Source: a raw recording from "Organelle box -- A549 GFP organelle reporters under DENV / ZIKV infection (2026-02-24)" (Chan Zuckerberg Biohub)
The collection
Live A549 human lung adenocarcinoma cells, each well carrying one GFP-tagged organelle marker, were imaged under four conditions (two uninfected wells, Dengue virus, Zika virus) so that organelles and cell form can be compared over time with and without infection. Nobody chose this field for what it shows; it may be uneventful.

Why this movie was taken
It is one of 17 uninfected control fields for the PEX3 marker (this one from well B6; the other control well is A6). Two grey panels show the same field. Left: GFP-tagged PEX3, marking peroxisomes, as the archive's maximum projection, which may not span the cells' whole depth; shown with gamma 0.7 and fixed contrast, so the brightest parts can saturate. Right: label-free phase reconstructed from brightfield, one plane. No virus was added to this well, and no channel reports infection. Spinning-disk confocal, 0.352 µm per pixel. Only 4 frames, at 0, 6, 12 and 18 h after the first; cells can move, divide or detach unseen between frames. No correction for bleaching, drift or focus. Machine-predicted nucleus and membrane channels are not shown.

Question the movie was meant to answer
In uninfected cells, how do the number, shape and arrangement of the cells and the distribution and brightness of the PEX3 signal compare across 18 h, as a baseline for the infected wells?

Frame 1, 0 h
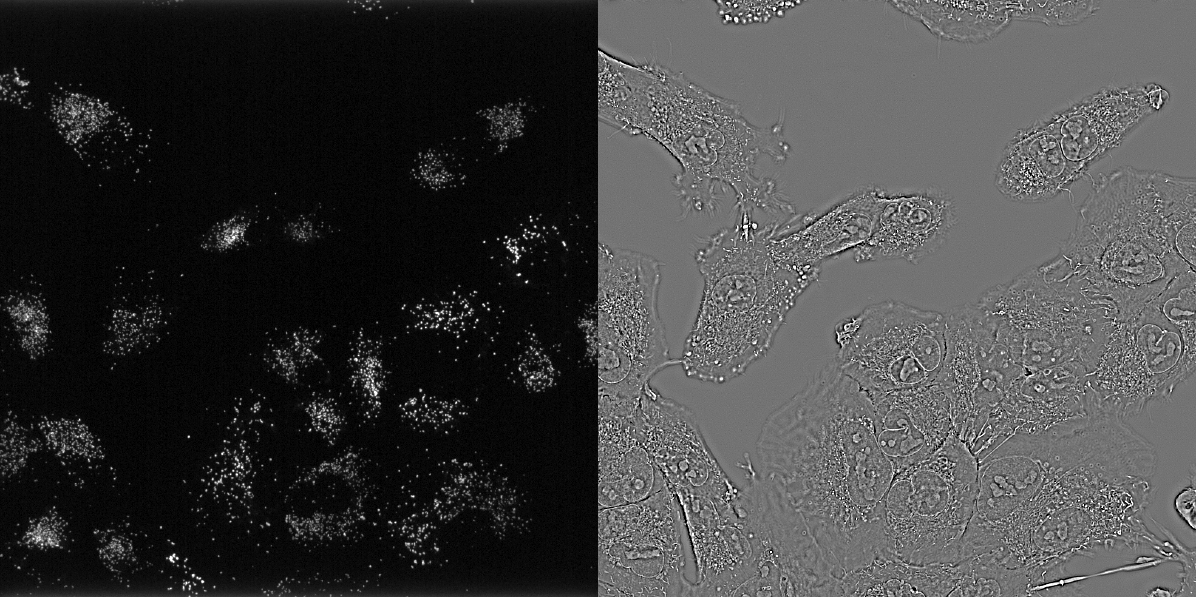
These are live A549 lung carcinoma cells, an epithelial-like line that crawls, divides and joins into sheets. Their peroxisomes are marked by GFP-PEX3, a membrane protein that normally works with PEX19 to insert other proteins into the peroxisomal membrane. Peroxisomes oxidise very-long-chain fatty acids, handle hydrogen peroxide and contribute to antiviral signalling. In mammalian cells they move along microtubules and multiply by growth and fission. In other work, dengue and Zika capsid bound PEX19 and flavivirus infection lowered peroxisome number, although the loss caused by Zika capsid did not need that binding (PMC8874546), so this uninfected well sets the baseline for such a loss.

The culture is subconfluent, with cells over about 70% of the substrate: flat cells with intact nuclei and nucleoli touch one another in an island, while looser cells extend protrusions into open substrate. No cell wholly in view is rounded for mitosis; a thick, rounded body without visible PEX3 is cut off at the field's edge and cannot be judged. Each cell holds many separate PEX3 puncta, densest beside the nucleus and sparser toward the edge, as expected if microtubules gather peroxisomes centrally. One elongated outline contains two adjacent nuclei flanked by two peroxisome clusters, either a binucleate cell or recently divided daughters.

Brightness and spread already vary: some cells carry compact, dim clouds, others larger, brighter, scattered puncta. This probably reflects differences in reporter expression and cell thickness, so the baseline is heterogeneous without any virus.

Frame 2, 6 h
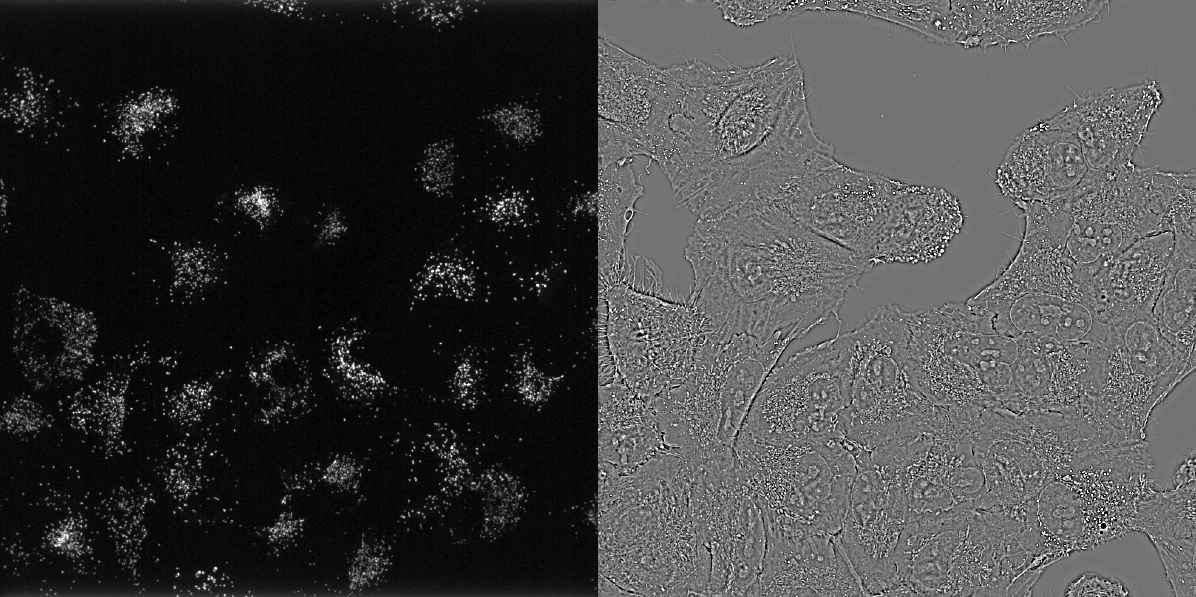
The A549 cells are closing ranks into a more continuous sheet, now covering about 84% of the substrate. Over 6 h, the loose cells above the island have flattened, broadened and met it, and the two-nucleus outline now touches the island too. Ragged protrusions have given way to broad, thin lamellae with straight striations, probably actin bundles under tension. More nuclei and PEX3 clusters now occupy the field; division and crawling in from outside could both contribute, but neither was caught.

Peroxisomes were reshuffled rather than lost. PEX3 remains in separate puncta beside nuclei, and several clouds now form crescents or rings around a nuclear gap, probably as cells spread and microtubules reposition their cargo. One large cell at the left of the island carries many dim puncta over a wide area around an empty centre. Steep edges and a fringe of retraction fibres suggest that it is pulling in rather than spreading, and its nuclear outline is not clear, so early mitotic rounding is possible but unproven. A lower-right cell has filled with coarse granules beside its nucleus, while its own fine, dim puncta lie in the same zone.

A cell border now runs between the two nuclei noted earlier, and each keeps its own peroxisome cluster. They are therefore probably two cells, and their matching fine, dim puncta suggest that they are sisters.

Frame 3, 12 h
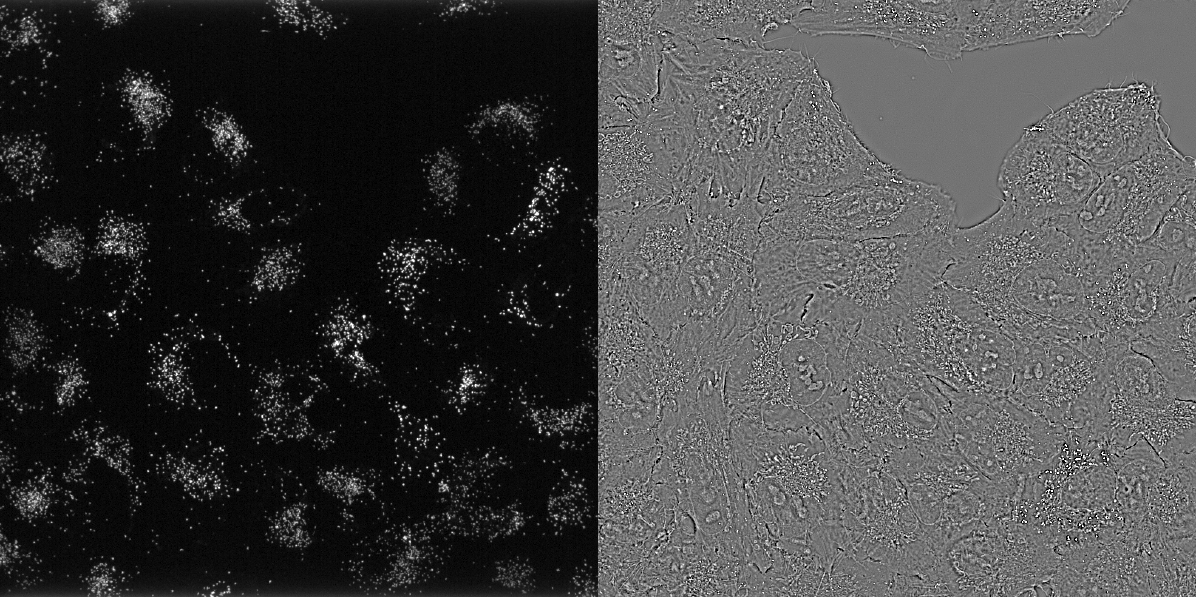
The A549 cells have nearly completed a continuous sheet. The upper-left group has spread into the main island, closing the cleft between them and the smaller gaps at the left and lower right; open substrate remains mainly along the top. Its border is now a smooth concave arc joining the two groups, probably held taut by actomyosin and cell adhesion. More nuclei and PEX3 clusters fill the field, so the cells are more crowded; division or immigration could explain this, but no rounded mitotic cell was caught.

Peroxisomes stay numerous and punctate, with no general dimming. Many sit to one side of a nucleus, with sparse puncta arcing around it, probably following microtubules as cells repack. The large cell with dim, dispersed puncta is no longer recognisable; two compact clusters of similarly fine, dim puncta lie nearby. They could be its daughters, or the cell may have contracted or moved. One lower-right cell keeps its coarse granules, perhaps lipid droplets or other vesicles, without an obvious PEX3 counterpart.

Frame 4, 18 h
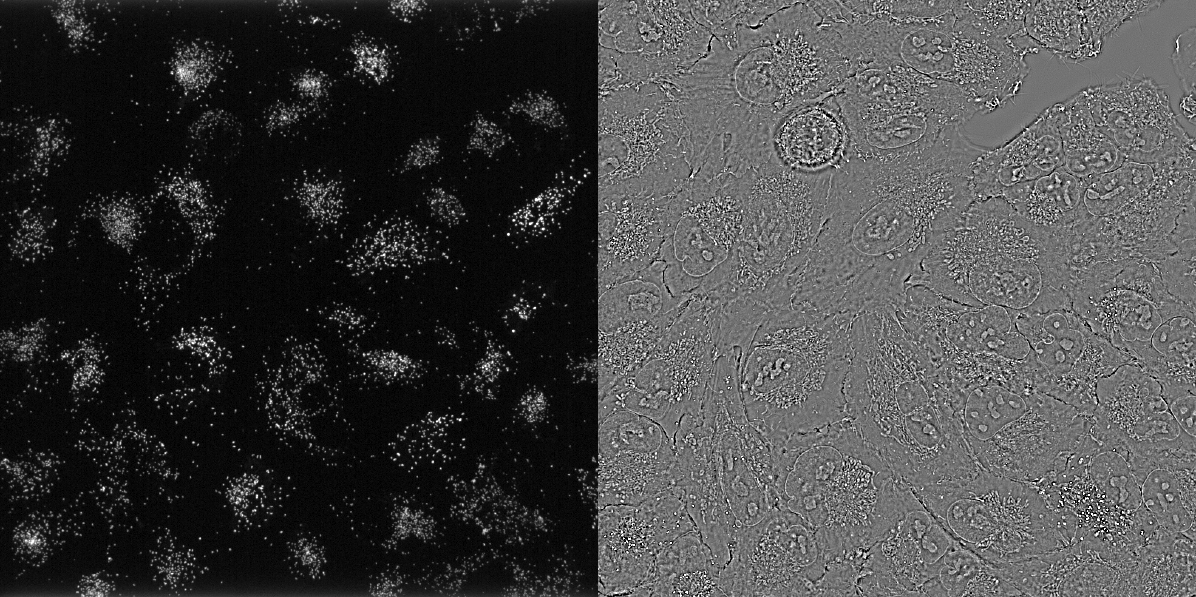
The A549 sheet has covered most of the remaining open substrate, leaving a narrow wedge at the upper right. Cells at the former concave border have spread across it as broad, striated lamellae.

Beside the gap, the two adjoining cells with fine, dim puncta have apparently become four. Four small, close-packed cells now each carry one compact cluster of that type, set apart from the brighter, coarser puncta of their neighbour. Both cells probably divided since 12 h and shared their peroxisomes: signal per cell is about a quarter lower than before, while the group's total is higher, as expected if daughters then regrow theirs. The mitoses themselves were missed, so arrival of similar cells is not excluded.

One cell, about 20 µm across, is sharply rounded, the first wholly in view. It is probably in mitosis, although no clear chromosome plate is visible and a dying or detaching cell is possible. Its PEX3 puncta form a dim, partial ring, fullest on one side of a sparse centre, as expected if chromosomes and spindle exclude peroxisomes; they do not form the two spindle-pole clusters reported in HeLa and HEK293 cells (PMC2633614). The dimness may mean low expression, or that the taller cell extends beyond the projected depth.

Elsewhere peroxisomes remain abundant and punctate, mostly clustered beside nuclei. The elongated cell at the right keeps its bright, coarse puncta, suggesting that such differences persist within cells. Over 18 h, this uninfected baseline is growing confluence and peroxisome rearrangement, without obvious general loss.

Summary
A549 cells spread, crawl and divide until they form a sheet, while microtubules probably position their peroxisomes, marked by GFP-PEX3. At 0 h, a lower island of touching cells and several looser, protruding cells left about 30% of the substrate bare. By 6 h the looser cells had flattened into striated lamellae and met the island. By 12 h they had largely merged with it, leaving a smooth concave edge, probably under actomyosin tension, around the remaining gap. By 18 h only a narrow wedge, about 2%, was open. Two adjoining cells with matching fine puncta had apparently become four between 12 and 18 h, and another cell had rounded, probably for mitosis. Division therefore probably added to the crowding, though none was caught in progress and cells could also have crawled in.

Peroxisomes stayed abundant and separate throughout. They rearranged among compact clouds, crescents and partial rings beside nuclei, probably following cell shape and microtubule organisation. Cells differed in punctum brightness, coarseness and spread at every time, with no general loss.

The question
The movie answers this partly. Comparing 0 with 18 h, PEX3 clusters rise by eye from about 25 to 40–45, and separate or elongated cells become a nearly continuous, crowded sheet; 6 and 12 h show the merging. Detected puncta rise about 1.8-fold, roughly in step with the cells, while the displayed brightness of a typical punctum stays the same within a few percent. All four frames show punctate, mainly perinuclear PEX3 with strong cell-to-cell variation. A second field of this well and one of the other control well also fill in to about 98% cover, with 1.4- to 1.5-fold more puncta and punctum brightness 5–7% lower. Infected wells must therefore be compared at matching density. Three fields are still few, and 6 h gaps hide most divisions and cell identities. Crowded puncta merge and are undercounted. Projection depth, gamma, possible saturation and bleaching prevent firm conclusions about peroxisome number or brightness per cell, which need raw, segmented data.

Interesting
1. The rounded cell at 18 h has a dim, one-sided peroxisome ring around a sparse centre. A spindle and chromosomes may exclude peroxisomes before they are shared between daughters. In HeLa and HEK293 cells, mitotic peroxisomes gathered at the spindle poles instead (PMC2633614), so this may be another stage, a different behaviour, or a dying cell. Image DNA, tubulin and full-depth PEX3 every few minutes.

2. Peroxisome appearance seems to run in families. Two adjoining cells, divided by a border by 6 h, keep matching fine, dim puncta, as do the four small cells in their place at 18 h; a cell beside them has bright, coarse puncta in all frames. Lineage across the gaps is only probable. Inherited reporter level could explain it: in yeast, high Pex3 clusters peroxisomes (PMC12238565). A stable metabolic state is another possibility. Track lineages, and compare PEX3 level with endogenous PMP70 and catalase.

3. A lower-right cell carries coarse phase granules, clearest from 6 to 18 h. Its PEX3 puncta are plentiful in the same zone but fine and dim, and at 12 and 18 h they coincide with granules no more than chance predicts. The granules may be lipid droplets, lysosomes or lamellar body-like vesicles; the phase image is one plane and identity is a guess. Stain with BODIPY and LysoTracker, and test whether oleate or starvation changes them.

